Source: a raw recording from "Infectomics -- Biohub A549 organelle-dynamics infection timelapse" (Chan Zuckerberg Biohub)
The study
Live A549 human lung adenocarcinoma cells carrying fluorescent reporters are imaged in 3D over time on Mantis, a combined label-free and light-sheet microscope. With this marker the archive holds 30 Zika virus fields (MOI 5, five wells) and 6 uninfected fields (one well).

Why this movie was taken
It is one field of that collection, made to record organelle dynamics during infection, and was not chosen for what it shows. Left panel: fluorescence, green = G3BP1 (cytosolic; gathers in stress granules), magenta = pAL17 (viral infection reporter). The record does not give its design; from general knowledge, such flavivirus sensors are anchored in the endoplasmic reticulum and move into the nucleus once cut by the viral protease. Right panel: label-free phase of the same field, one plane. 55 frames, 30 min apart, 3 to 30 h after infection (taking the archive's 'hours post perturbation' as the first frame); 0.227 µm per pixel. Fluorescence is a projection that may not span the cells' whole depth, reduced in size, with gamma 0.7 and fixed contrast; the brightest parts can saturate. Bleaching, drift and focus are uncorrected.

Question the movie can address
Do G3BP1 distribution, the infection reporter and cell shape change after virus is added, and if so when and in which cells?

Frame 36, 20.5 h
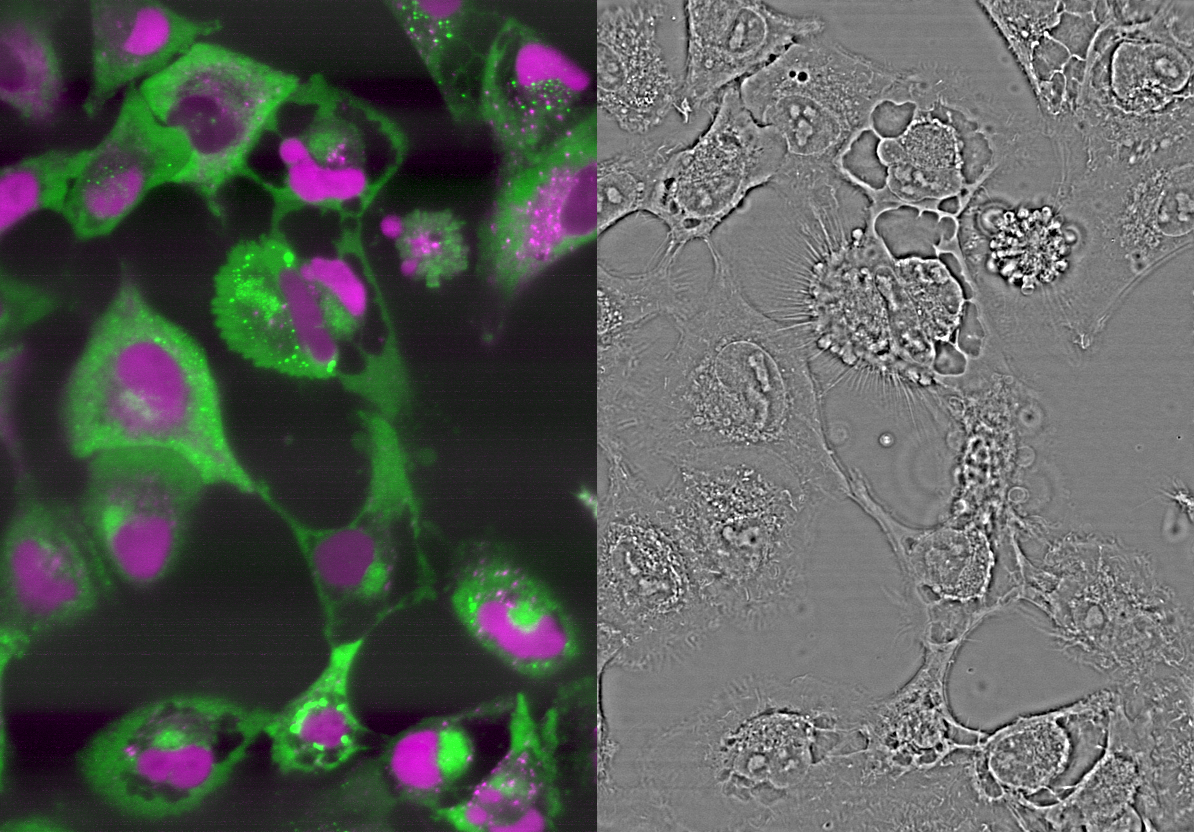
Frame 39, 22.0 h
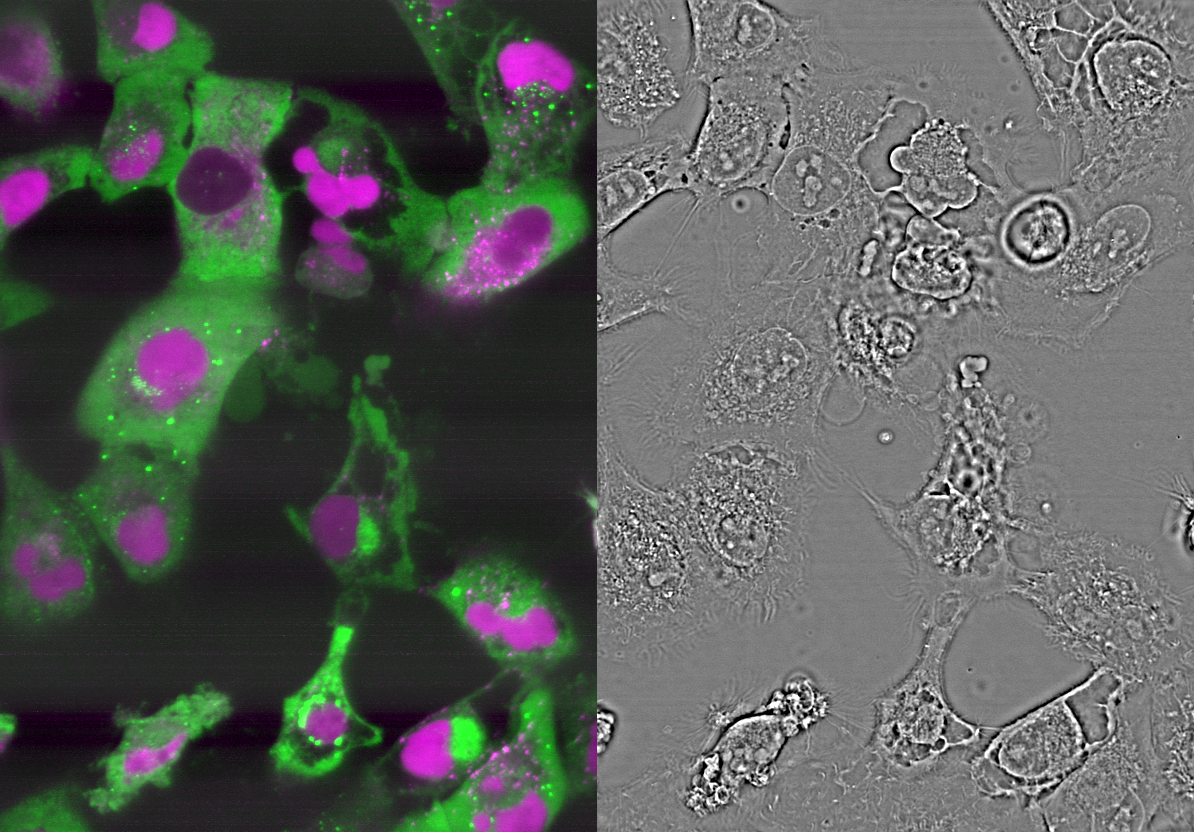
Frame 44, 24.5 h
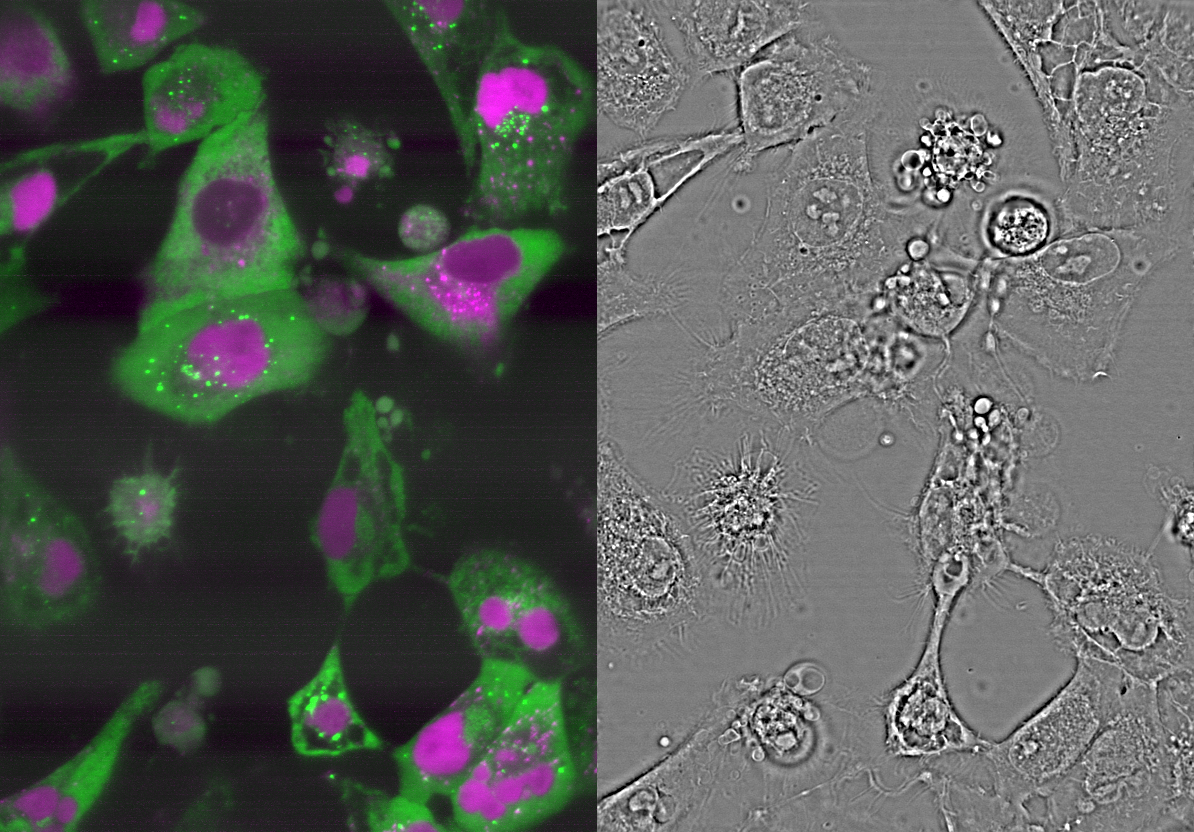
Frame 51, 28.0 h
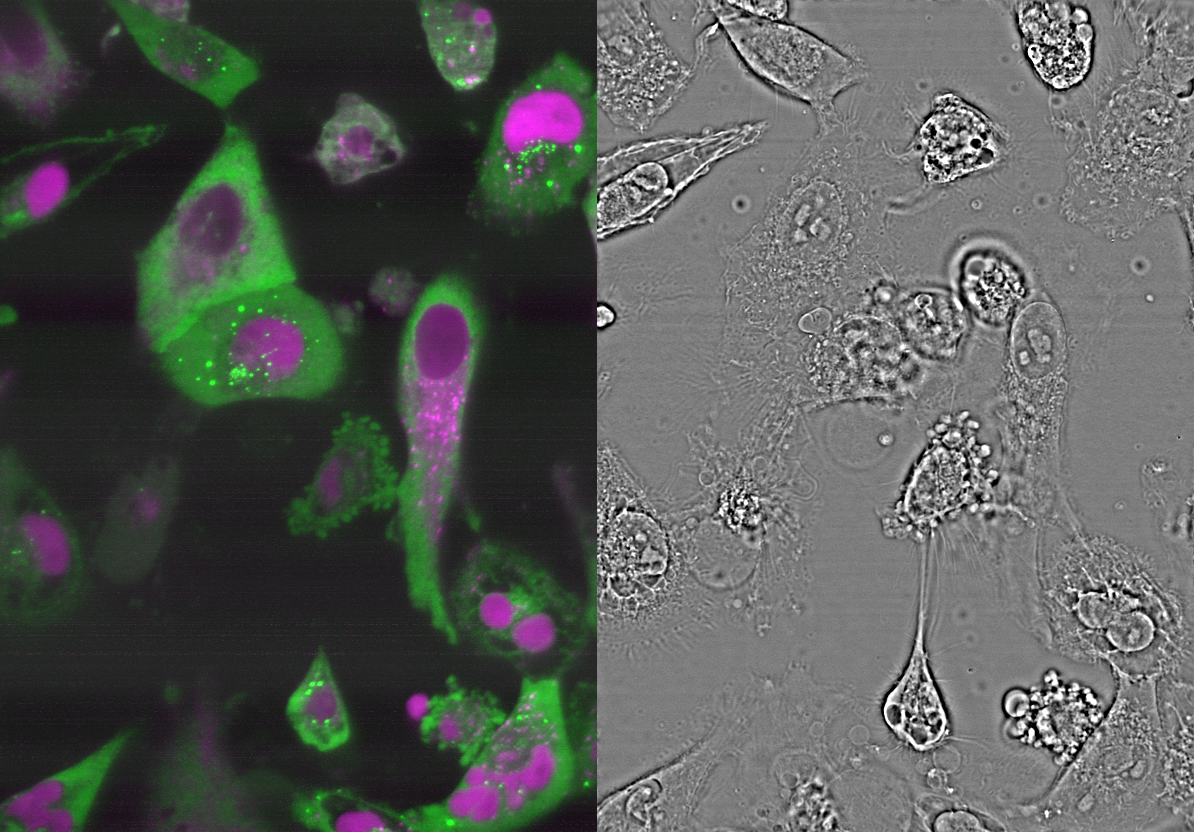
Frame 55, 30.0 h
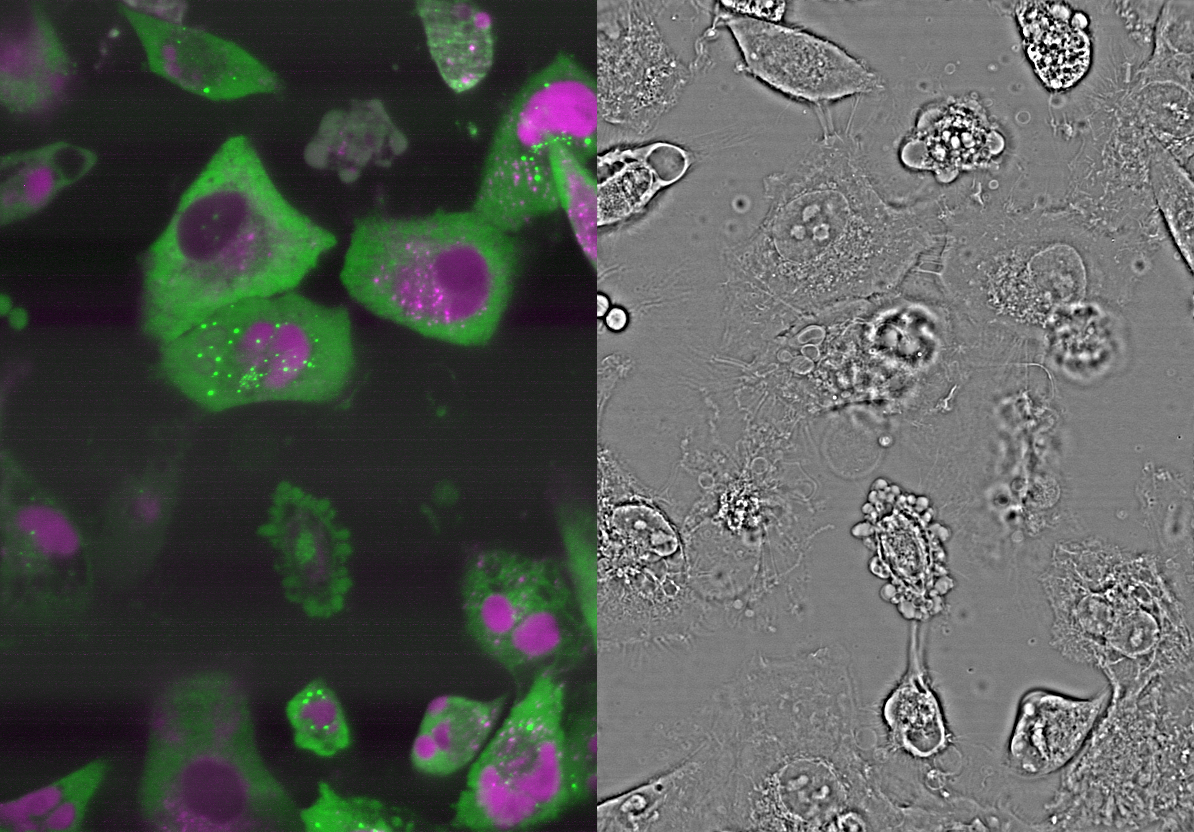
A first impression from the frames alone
A reporter-rich nucleus becomes two bodies in a cell that stays attached for about 7 h. Seen: the nucleus is single but indented beside a G3BP1/reporter-rich area through about 22 h. From 23 h it appears as two rounded reporter-rich bodies, still paired at 30 h. No mitotic rounding appears in the shown frames, and the cell stays spread and vacuolated. Inference: a growing juxtanuclear compartment or perinuclear cytoskeleton may pinch the nucleus into deep lobes or split it, without division or prompt apoptosis. The notes describe nuclear indentation but not this outcome. Two overlapping cells or a thin unseen bridge remain possible.

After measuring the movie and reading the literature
An infected cell's nucleus appears to split
In one Zika-infected lung cell the nucleus bent into a crescent, narrowed and came to look like two rounded bodies without visible cell division, but a nucleus in an uninfected cell did something similar, so the virus need not be the cause.

What could not be tested comes first: no 3D stack, DNA or lamin marker was available, so a severed nucleus is not shown, and infected and uninfected cells were not counted, so virus dependence is not shown. The control comparison I could make went against virus specificity.

What is seen is one event in one cell. From 3 to 12 h the cell has a single ovoid nucleus with a shallow notch. As the reporter fills it the outline becomes lobed, and by 17.5-21 h it is a crescent facing a G3BP1-rich patch. The crescent then stretches. Neck signal equals lobe signal until 22.5 h, falls to 0.84 at 23 h and 0.61 at 24.5 h, and is 0.30-0.53 after 26 h. The mask is two objects from 25.5 to 29 h, 9-10 µm apart to 30 h. Phase shows two adjoining outlines in one attached cell. No mitotic rounding appears in the examined frames.

Several measurements count against a clean split. The mask merges again at 29.5-30 h, summed reporter falls about 36% from 22 to 24 h, and the saddle rises to 0.53 at the end. The projection may not span the cell, so a bridge outside its depth could look like a gap. The single-plane phase image makes pure projection less likely but cannot exclude a bridge.

The proposed cause is weaker. The patch sits in the concavity while the crescent forms, but fades by about 22-23 h, before the cut completes, and the cleft forms to one side of it. In uninfected D6_0000 one daughter cell's lobed nucleus looks almost single at 22.5 h, then dumbbell-shaped, then two bodies until 30 h, and lobed or double nuclei are common in both control fields. That cell had just divided, whereas the target had been near-ovoid for hours, so the match is not exact. Of 3 other infected movies, C5 has one partial repeat and one nucleus going the opposite way; B6 has one recently divided cell with spreading lobes.

The best reading, for this cell only, is interphase nuclear dysmorphia ending in fission or near-fission, with infection a possible but unproven contributor. The nearest opened papers report vimentin at nuclear concavities in another cancer line and a vimentin-caged Zika aggresome beside the A549 nucleus; linking them here is inference. The record has no paper, and targeted searches found no report of Zika-driven nuclear fission. The 3D stack and a blinded count over all 36 fields would decide.

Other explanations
1) Virus-specific pinching by the juxtanuclear G3BP1-rich compartment (about 15%). For: the crescent faces the patch from 17.5 to 21 h; one C5 nucleus follows a similar course. Against: the patch fades by about 22-23 h, before the cleft completes; the cleft forms to one side and holds reporter puncta, not the patch; other infected nuclei indent without splitting; a C5 dumbbell reverses to a bean; lobes separate without virus. 2) Projection effect: bridge or lobe leaving the imaged depth, or a cryptic binucleate or overlapping pair sliding apart (about 10%). For: a seam between lobes at 15-16.5 h, the drop in summed reporter at 22-24 h, the partial re-merging at 29.5-30 h. Against: phase, a separate single plane, also shows two rounded outlines, and the neck was continuous to 22.5 h. 3) Apoptotic fragmentation (about 3%): against, two large smooth bodies and no blebbing for 5-7 h, although the nucleus halves in area and the cell retracts. 4) Missed mitosis (about 1%): no rounding or nuclear loss in frames 20-55. 5) Two overlapping cells (about 1%): one nucleus tracked, no second cell enters.

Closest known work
Nearest opened: PMC11647624 (selected passages): perinuclear vimentin accumulates at nuclear concavities and is needed for nuclear dysmorphia in MDA-MB-231 cells. Same: lobulated nuclei with perinuclear material in the concavity. Differs: no virus, and no splitting in the passages read. PMC13288479 (opened, selected passages): Zika and West Nile replication vesicles cluster on one side of the nucleus in A549 as vimentin-caged aggresomes, with a microtubule cage around them and the nucleus. Same cells and virus, and a plausible identity for the patch; differs: nothing on nuclear fission in the passages read. What is left as new: a live sequence, in one infected A549 cell, from indented nucleus to two bodies. PMC12863304 and PMC8765745 (abstracts only): interphase nuclei damaged or broken under paclitaxel; differs: drug. PMC8019731 (abstract only): microtubule-dependent neutrophil hypersegmentation with H. pylori; differs: cell and microbe. PMC13517270 (opened): Zika NS3 and a replication-compartment-like structure; my nuclear-shape terms found no match. PMC5850402 (abstract only): live Zika reporter; no splitting in the abstract shown.

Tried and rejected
Tests the claim needs and could not get: 3D stack for a bridge; DNA and lamin markers; faster imaging; a blinded count of splitting nuclei in infected and uninfected fields (not done; my call budget is spent). Came out against virus specificity: absence in controls. Rejected: saturation, at most 0.6% clipped; missed mitosis from the frame-by-frame mask, with mitoses readily visible elsewhere (B6 frame 18; D6_0000 frame 29). Weak measurements: watershed lobe areas before 22 h were unstable and not used as lobe sizes; the lobe-distance tracker failed at frame 41; the C5 mask touched neighbours and did not separate the lobes, so that repeat rests on the eye. A D6_0008 cell that looks double at 30 h was not tracked frame by frame and is not counted.

